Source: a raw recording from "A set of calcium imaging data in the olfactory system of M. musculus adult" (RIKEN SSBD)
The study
Two-photon GCaMP imaging in living mice of sensory neuron cell bodies, their axon terminals in olfactory bulb glomeruli, and mitral/tufted cells, comparing activity during nasal airflow and during odors at several dilutions.

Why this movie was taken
It is one of many odor trials, not chosen for its content, and may be uneventful. A tracheotomized mouse receives artificial sniffing (one cycle per 0.6 s, inferred) and ethyl hexanoate 1:100 (inferred from the file label) for 12 s. GCaMP3 reports calcium in mitral/tufted cells, inferred to be dendrites in glomeruli. Both panels show the same 207 x 32 µm strip, 0.66 µm per pixel. Top: fluorescence, lightly smoothed. Bottom: dF/F against the mean of 48-53 s, blurred by 4 µm: black no change, red +30%, yellow +80%, white +150% or more, blue -25%, cyan -50%. 263 frames, 0.106 s apart, each the mean of 3 scans, cover 48.0-75.8 s of an 81 s recording. Odor onset, about 55 s, is inferred from signal timing in sampled trials, not recorded. No motion or bleaching correction; detector offset not subtracted.

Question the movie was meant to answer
Does calcium signal in this strip change around the odor exposure, and if so where, when and in which direction?

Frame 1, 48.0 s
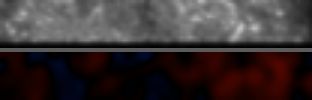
Mitral and tufted cells are the output neurons of the olfactory bulb. Each typically sends one apical dendrite into a single glomerulus, where it branches into a tuft and receives glutamate from sensory axons that share one odorant receptor. Periglomerular and short-axon cells shape that input, largely by inhibition, so an odor can excite some glomerular outputs and suppress others. GCaMP3 follows the calcium that enters as the dendrites depolarize and spike, but smooths it over hundreds of milliseconds. Artificial sniffing also matters, because in other work airflow alone drives sensory neurons, some of which are mechanosensitive. The trial asks how ethyl hexanoate changes this airflow-driven activity.

Here the dendritic neuropil fills two broad, finely textured territories separated by a dimmer gap, probably parts of neighbouring glomeruli with a border between them. Brighter spots and short processes, probably thicker dendrites or strongly labelled branches, stand out in the neuropil.

The tissue is at rest with respect to odor, about 7 s before the inferred onset. Calcium lies close to its baseline mean, slightly raised across much of the territory with the brightest processes and slightly lowered in patches of the other. This could be sniff-coupled or spontaneous activity, but one frame cannot separate that from noise or slight movement.

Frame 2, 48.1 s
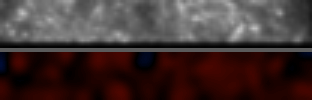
The mitral/tufted dendrites remain at their resting level, with no calcium event that stands out from frame-to-frame flicker. The territory that had patches below baseline now sits slightly above it, while the outer part of the territory with the brightest processes has slipped back toward baseline. The contrast between the two territories suggested at 48.0 s therefore doesn't hold up and shouldn't be read as a lasting difference in activity.

The small patches rearrange within 0.1 s. GCaMP3 usually takes hundreds of milliseconds to decay, so photon noise or slight tissue movement probably explains much of this patchwork better than dendrites switching on and off. The faint elevation now shared by both territories could still include a sniff-driven component, since airflow can reach many glomeruli together. If so, it should recur about every 0.6 s, which two frames cannot show.

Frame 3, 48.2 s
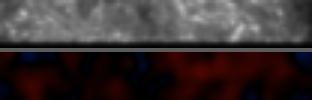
The mitral/tufted dendrites are still at rest, and no glomerular response has begun. The faint elevation that both territories shared at 48.1 s has mostly faded beside the dim gap, where calcium is back at baseline or slightly below. The territory with the brightest processes stays weakly raised over much of its neuropil, as it has in all three frames, although its patches keep shifting.

A weak signal that outlasts the flicker fits GCaMP3's slow decay better than the small patches do, so these tufts may carry a little residual calcium from sniff-driven or spontaneous input. The excess is small, however, and slight movement could produce it. Gradual bleaching could also add to it, since these frames open the baseline window and would sit above its mean. Three frames span only about a third of a sniff cycle, so coupling to airflow remains untested.

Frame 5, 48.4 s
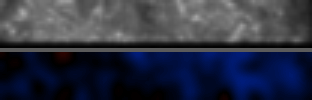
The mitral/tufted dendrites show their first coordinated change, a decline with no sign of excitation. Across the territory with the brightest processes, the signal goes from about 4% above to 7% below baseline in 0.2 s. The outer part and the dim gap dip first, then most of the territory follows. The other territory slips only about 2% below baseline, so the drop is shared but uneven.

The odor is still several seconds away, so this isn't odor-evoked inhibition. Calcium is more likely clearing between sniff-driven inputs. Falling through baseline needn't mean suppression, because that baseline is a mean over several seconds and would include any airflow-driven peaks. The thick oblique process and nearby spots dim along with the neuropil around them and stay in place, so sideways movement doesn't explain the drop, though a small shift in depth remains possible. A rebound about every 0.6 s would fit sniff coupling.

This quick reversal argues against the residual calcium and bleaching suggested at 48.2 s as main causes of the earlier excess.

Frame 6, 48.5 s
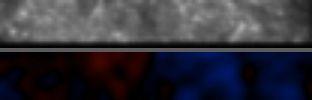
The mitral/tufted dendrites in the two territories now part ways, although the difference is still small. The territory without the oblique process recovers from its slight dip at 48.4 s. Its neuropil beside the dim gap rises weakly above baseline, while patches farther out stay at or just below it. The territory with the brightest processes remains modestly low for a second frame, so its decline lasts longer than most of the earlier flicker.

The rise ends near the dim gap, as it would if one glomerulus received a little sniff-driven or spontaneous input that its neighbour did not. GCaMP3 can rise this quickly, but a similar contrast at 48.0 s vanished in one frame. Beside the oblique process, a bright spot returns to about baseline while the neuropil around it stays low, which fits a slight shift of focus better than renewed input. Less than one sniff cycle has passed, so rhythm remains untested.

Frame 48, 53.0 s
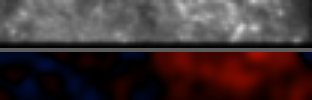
The mitral/tufted dendrites in the territory with the brightest processes now take up calcium together. From about 7% below baseline at 52.6 s, they pass baseline at 52.8 s and reach roughly 10% above it by 52.9 s, with patches near 20% at 53.0 s. The neighbouring territory also starts low but recovers only to a patchy baseline. The rise largely stops at the dim gap, as expected if one glomerulus receives stronger input.

This is the latest of a regular series. Since 48.5 s the territory has peaked about every 0.6 s, at 48.7, 49.3, 49.9 and 50.5 s and onward, with peaks from about baseline to 10% above it. That is the sniff period, so with odor onset still about 2 s away, airflow-driven sensory input is the best explanation. In other work, airflow drives sensory axons in about half of glomeruli (PMC13116878). The neighbouring tufts follow the same rhythm in phase but less than half as strongly. The oblique process brightens in place with its surroundings and the tissue hardly shifts, so synaptic drive explains the rhythm better than movement. Pulse height varies from sniff to sniff, as it would if airflow alone were a weak stimulus.

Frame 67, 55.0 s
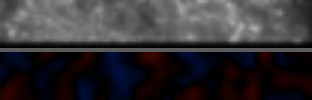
The mitral/tufted dendrites have lost the calcium rise seen at 53.0 s, and no odor response is visible at the inferred onset. In the territory with the brightest processes, that rise fell back within 0.2 s and a second, slightly larger one followed at 53.5-53.6 s, about 12% above baseline. The next upswings, near 54.0 and 54.8 s, barely reached baseline, and calcium dropped to about 8% below it at 54.5 s. It dipped weakly at 54.9 s and is at a patchy baseline again now. The neighbouring territory shared the 54.5 s trough more faintly and recovered too.

The upswings keep roughly to the 0.6 s sniff cycle while their height changes severalfold. Airflow-driven input that varies from sniff to sniff could produce this, perhaps because a weak stimulus recruits a different number of sensory neurons each time, or because spontaneous firing adds to some cycles.

The tissue shifts sideways by only about 0.3 µm at 54.8-54.9 s and doesn't go out of focus at the deeper trough, so movement may contribute to the brief 54.9 s dip but isn't a convincing cause of the larger swings.

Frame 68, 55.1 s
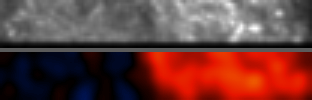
The mitral/tufted dendrites in the territory with the brightest processes have abruptly begun to take up calcium. Within one frame, nearly all of this territory goes from a patchy baseline to roughly 30% above it, with about 45% at a bright spot beside the oblique process. The 53.0 s rise filled the same area but was smaller and took several frames to build.

Sensory axons sharing one receptor probably released glutamate onto the whole tuft together. In other work, gap junctions and glutamate spillover within a glomerulus help synchronize its output neurons. The oblique process brightens in place, and the rise stops near the dim gap, so a focus shift is an unlikely main cause.

The timing fits a first odor-bearing sniff, but onset is only inferred, and a strong airflow-driven or spontaneous burst remains possible until the signal persists or repeats. The neighbouring territory stays at or slightly below baseline, within its flicker, so lateral inhibition isn't shown.

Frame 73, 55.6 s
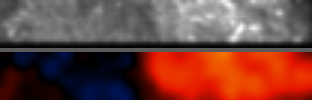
The mitral/tufted dendrites in the territory with the brightest processes complete one large calcium pulse and are now partway down from it. Calcium climbs from roughly 30% to about 65% above baseline by 55.3 s, reaching about 80% in a band near the oblique process, then falls across the whole territory to roughly 35%. The peak is more than five times the pre-odor rises, which favours odor-driven input over ordinary airflow drive, though one pulse cannot exclude a strong burst.

A brief volley of glutamate from sensory axons during one inhalation would give this fast rise. Firing then probably drops as the odor-bearing air passes, perhaps helped by periglomerular inhibition, while GCaMP3 decay shapes the slower fall. If sniffing sets the pace, calcium should climb again from this raised level within about 0.2 s.

The neighbouring tufts don't join in. A weak dip near the gap persists throughout, but it was already present at 55.1 s and is too small to establish lateral inhibition.

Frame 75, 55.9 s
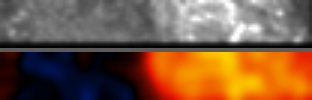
The mitral/tufted dendrites in the responding territory are taking up calcium again before the first pulse has cleared. From roughly 35% above baseline at 55.6 s, the whole territory climbs through 55.7 s to about 55% on average, again highest, at 70-75%, in the band near the oblique process. This second rise starts about 0.6 s after the first, as predicted for a sniff-paced response. A second inhalation probably brought odor back to the sensory neurons, whose axons released another volley of glutamate onto the same tufts. Repetition makes an isolated spontaneous burst less likely, though two pulses do not establish a lasting rhythm.

Because GCaMP3 decays slowly, this pulse builds on calcium signal left from the first, so its peak height is not a direct measure of input strength.

The neighbouring tufts remain patchy and weakly below baseline. Their dip does not visibly deepen as the active territory rises, giving no new support for lateral inhibition.

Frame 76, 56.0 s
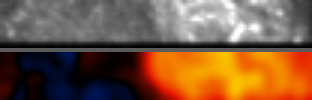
The mitral/tufted dendrites in the responding territory are at or near the top of their second pulse. Their calcium stays about 55% above baseline on average and about 70% in the brightest band, with only a slight further gain in parts of the territory near the dim gap. After the climb at 55.7-55.9 s, this levelling suggests that calcium entry now roughly matches clearance, probably because the second volley of sensory input is waning. GCaMP3's slow response also rounds off the peak. The top comes about 0.6 s after the first at 55.3 s and is about 10 percentage points lower, although it started from a raised level. The second input may therefore have been somewhat weaker, through sensory adaptation or presynaptic inhibition, but this signal cannot separate those.

In the neighbouring tufts the weak dips break up, and some patches move slightly above baseline. Such reshuffling within 0.1 s looks like flicker. The territory as a whole is only about 1% below baseline, too little to show or exclude inhibition, since GCaMP3 reports suppression poorly when resting calcium is low.

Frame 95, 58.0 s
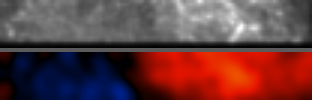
The mitral/tufted dendrites in the responding territory are still being driven about 3 s after the inferred onset, in pulses riding on raised calcium. Since 56.0 s they have peaked at 56.5, 57.1 and 57.6 s, one pulse per sniff, at about 55-60% above baseline. The latest fell from about 54% to 27%. This last peak comes four sniff cycles after the first at 55.3 s, which supports odor input renewed with each inhalation. Peak height has slipped only a little from the first pulse, so adaptation is modest so far. Calcium never clears fully, probably because GCaMP3 decay outlasts the sniff interval.

The neighbouring tufts now sit about 3-5% below baseline, a shift that alone could reflect weaker airflow drive, bleaching or drift. More telling, their sniff rhythm has nearly gone: they vary by only about 1-3% within a cycle, less than most swings before odor. Loss of a rhythm is hard to blame on drift, and suggests that odor is suppressing the airflow-driven input or the response to it. Lateral inhibition could do this, as stronger excitation goes with more suppression in other mitral/tufted glomeruli in other work (PMC11908152). Inhibition of their own sensory neurons is another possibility.

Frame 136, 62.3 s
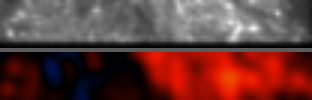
The mitral/tufted dendrites in the responding territory still take up calcium with each sniff about 7 s into the inferred odor period, but at a lower level. Peaks have declined steadily from about 53% at 58.3 s to 30-35% after 61 s. The latest reached about 31% at 61.9 s, fell to 12% at 62.1 s and is climbing again through 24% now. The 61.9 s peak comes 6.6 s, or eleven sniff cycles, after the first at 55.3 s, strengthening the case for sniff-paced input.

Troughs have fallen by more than ten percentage points too, so the drive has probably adapted, through sensory-neuron desensitization or presynaptic inhibition of their axons. The tissue has drifted about 1 µm sideways since before odor, so drift could also contribute, though the thick processes remain recognizable.

The neighbouring tufts have crept from about 5% below baseline to slightly above it. Their fine processes look sharper than at 58.0 s, so part of this rise may be optical. They dip weakly at the active territory's peak and rise during its trough in this one cycle, but earlier pulses brought no such regular opposition. Their own sniff rhythm remains nearly absent, as it would if odor still suppresses their airflow drive.

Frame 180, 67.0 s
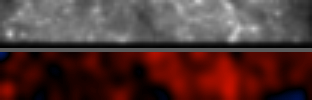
The mitral/tufted dendrites in the responding territory are still driven in sniff-paced pulses at the end of the inferred odor period. From roughly 10% above baseline at 66.3 s, their calcium climbs to about 37% at 66.7 s, then falls to about 12%. Every peak since 62.4 s has lain between about 31% and 37%, so the response has levelled off below its early strength. Adaptation that reaches a plateau would explain this better than steadily progressing bleaching or desensitization. The latest peak comes 11.4 s, or nineteen sniff cycles, after the first, so the timing still fits sniff-paced input.

The current low need not mean odor has ended; a missing or weaker rise by about 67.3 s would be better evidence.

The neighbouring tufts have stayed within about 5% of baseline and still show no clear sniff rhythm, so whatever quieted their airflow response has lasted through the odor period. They end about 5% above baseline. Their lack of a consistent dip at the active territory's peaks weakens the case for pulsed lateral inhibition, but a steadier suppression remains possible. Their recovery also argues against lasting bleaching as the cause of their earlier dip.

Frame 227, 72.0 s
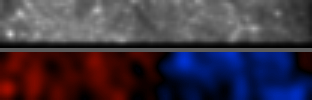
The mitral/tufted dendrites exchange roles as odor ends. The responding territory misses the pulse due near 67.3 s, and its calcium drops from about 11% above baseline at 67.1-67.2 s to 7% below it by 67.6 s. The neighbouring tufts, silent throughout the odor, start to take up calcium at 67.1 s. They reach 23% above baseline by 67.3 s and about 34% at 68.5 s, with bright spots beyond 50%. Activity surges again at 69.1 s, falls to about 10% by 70.2 s and persists at a few percent now, with small sniff-paced swings.

This is an off-response, with the whole territory rising together up to the dim gap. The tissue doesn't shift as it begins, so movement is not the cause. Release from suppression is a good explanation: sensory neurons, or the tufts themselves, could rebound once odor stops inhibiting them. In other work, odor-inhibited periglomerular-layer cells can rebound (PMC3578271), and some mitral/tufted cells signal a fall in concentration (PMC6397952). Excitation by a lower concentration as odor washes out would also fit.

The formerly responding territory now stays about 9-10% below the pre-odor mean with small sniff-paced swings. Its airflow drive may be adapted, or the now-active neighbour may inhibit it. Slow drift could deepen the deficit.

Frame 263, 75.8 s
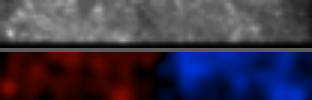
The mitral/tufted dendrites in both territories have settled into small sniff-paced swings at altered levels. The formerly responding territory has stayed about 9-10% below the pre-odor mean since 72.0 s, with no upswing like those before odor. Its sniff-paced swing is less than half its pre-odor size. Because that mean includes airflow-driven peaks, losing those peaks could account for much of the deficit, but calcium also sits slightly below the usual pre-odor troughs. Sensory adaptation or lingering inhibition remains plausible.

The deepest deficits keep much the same places, beside the dim gap and toward the outer edge, so this is a lasting offset rather than flicker. The roughly 1 µm sideways drift since before odor could also leave such a fixed pattern.

The neighbouring tufts remain about 7% above baseline on average, the tail of their off-response or a small optical offset. They pulse with airflow again, reaching about 14% at 73.3 s and 10% at 75.0 s, in step with the weak swings next door. Regaining a rhythm they lacked during odor fits airflow drive that odor had suppressed.

Overall, one territory gave a sniff-paced, partly adapting excitation, and its neighbour gave a strong off-response after losing its airflow rhythm. Which circuit suppressed the neighbour is not shown.

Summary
Mitral/tufted dendrites receive glutamate from sensory axons in their glomerulus, and GCaMP3 reports the resulting calcium. The strip holds two neuropil territories, probably neighbouring glomeruli. From 48 to 55 s both pulsed weakly every 0.6 s, peaking up to about 12% above baseline in the territory with the brightest processes, as airflow-driven input would. At 55.1 s that territory took up calcium together, peaking near 65% at 55.3 s. It then pulsed with every sniff until 66.7 s. Peaks fell to 30-37% by about 61 s and levelled off, which suggests adaptation to a plateau. Meanwhile the neighbour sat up to about 5% low early on and nearly lost its sniff rhythm. As the active territory missed its next pulse and fell below baseline, the neighbour switched on: calcium rose from 67.1 s, peaked near 34% at 68.5 s and declined to about 10% by 70.2 s. Afterwards the neighbour pulsed weakly with airflow at a slightly raised level, while the formerly active territory stayed 9-10% below its pre-odor mean.

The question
Yes, calcium changes in both territories, at opposite ends of the exposure. The territory with the oblique process is excited from 55.1 to about 67.3 s, paced by sniffing, then sits below baseline. Its neighbour gives an off-response from 67.1 s, largest until about 69.5 s. All three other trials of the same odor show the same pair of responses with similar timing, the neighbour peaking at about 36-40%. The roughly 12 s separation matches the exposure, but onset was inferred from signal timing, so true latencies cannot be measured. Slow drift of about 1 µm limits confidence in small lasting offsets, not in these large, abrupt changes. Without a blank or another odor, odor specificity cannot be proved.

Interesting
1. The neighbour reports odor ending. Rebound from inhibition in sensory neurons or tufts, or excitation by falling odor concentration, could cause this. Confidence in the event is high and in its cause low. Imaging sensory terminals in the same glomerulus, varying odor duration and concentration, and blocking GABA receptors would separate these.

2. The neighbour's sniff-paced swing falls to less than half its pre-odor size early in the odor, here and in the other trials, and returns afterwards. Odor probably suppresses airflow drive, through sensory-neuron inhibition or interglomerular circuits. Confidence in the loss is moderate, because the swings are only a few percent. Pausing airflow and silencing short-axon cells would test it.

3. In the active territory the mean level falls more than the pulses do, so adaptation may remove a sustained component more than the phasic drive. Confidence is moderate, because GCaMP3 summation complicates this. Imaging terminals and dendrites together, with presynaptic GABA-B receptors blocked, could locate the adaptation. The later deficit recurs in every trial, but adapted airflow drive, inhibition and drift remain possible causes.

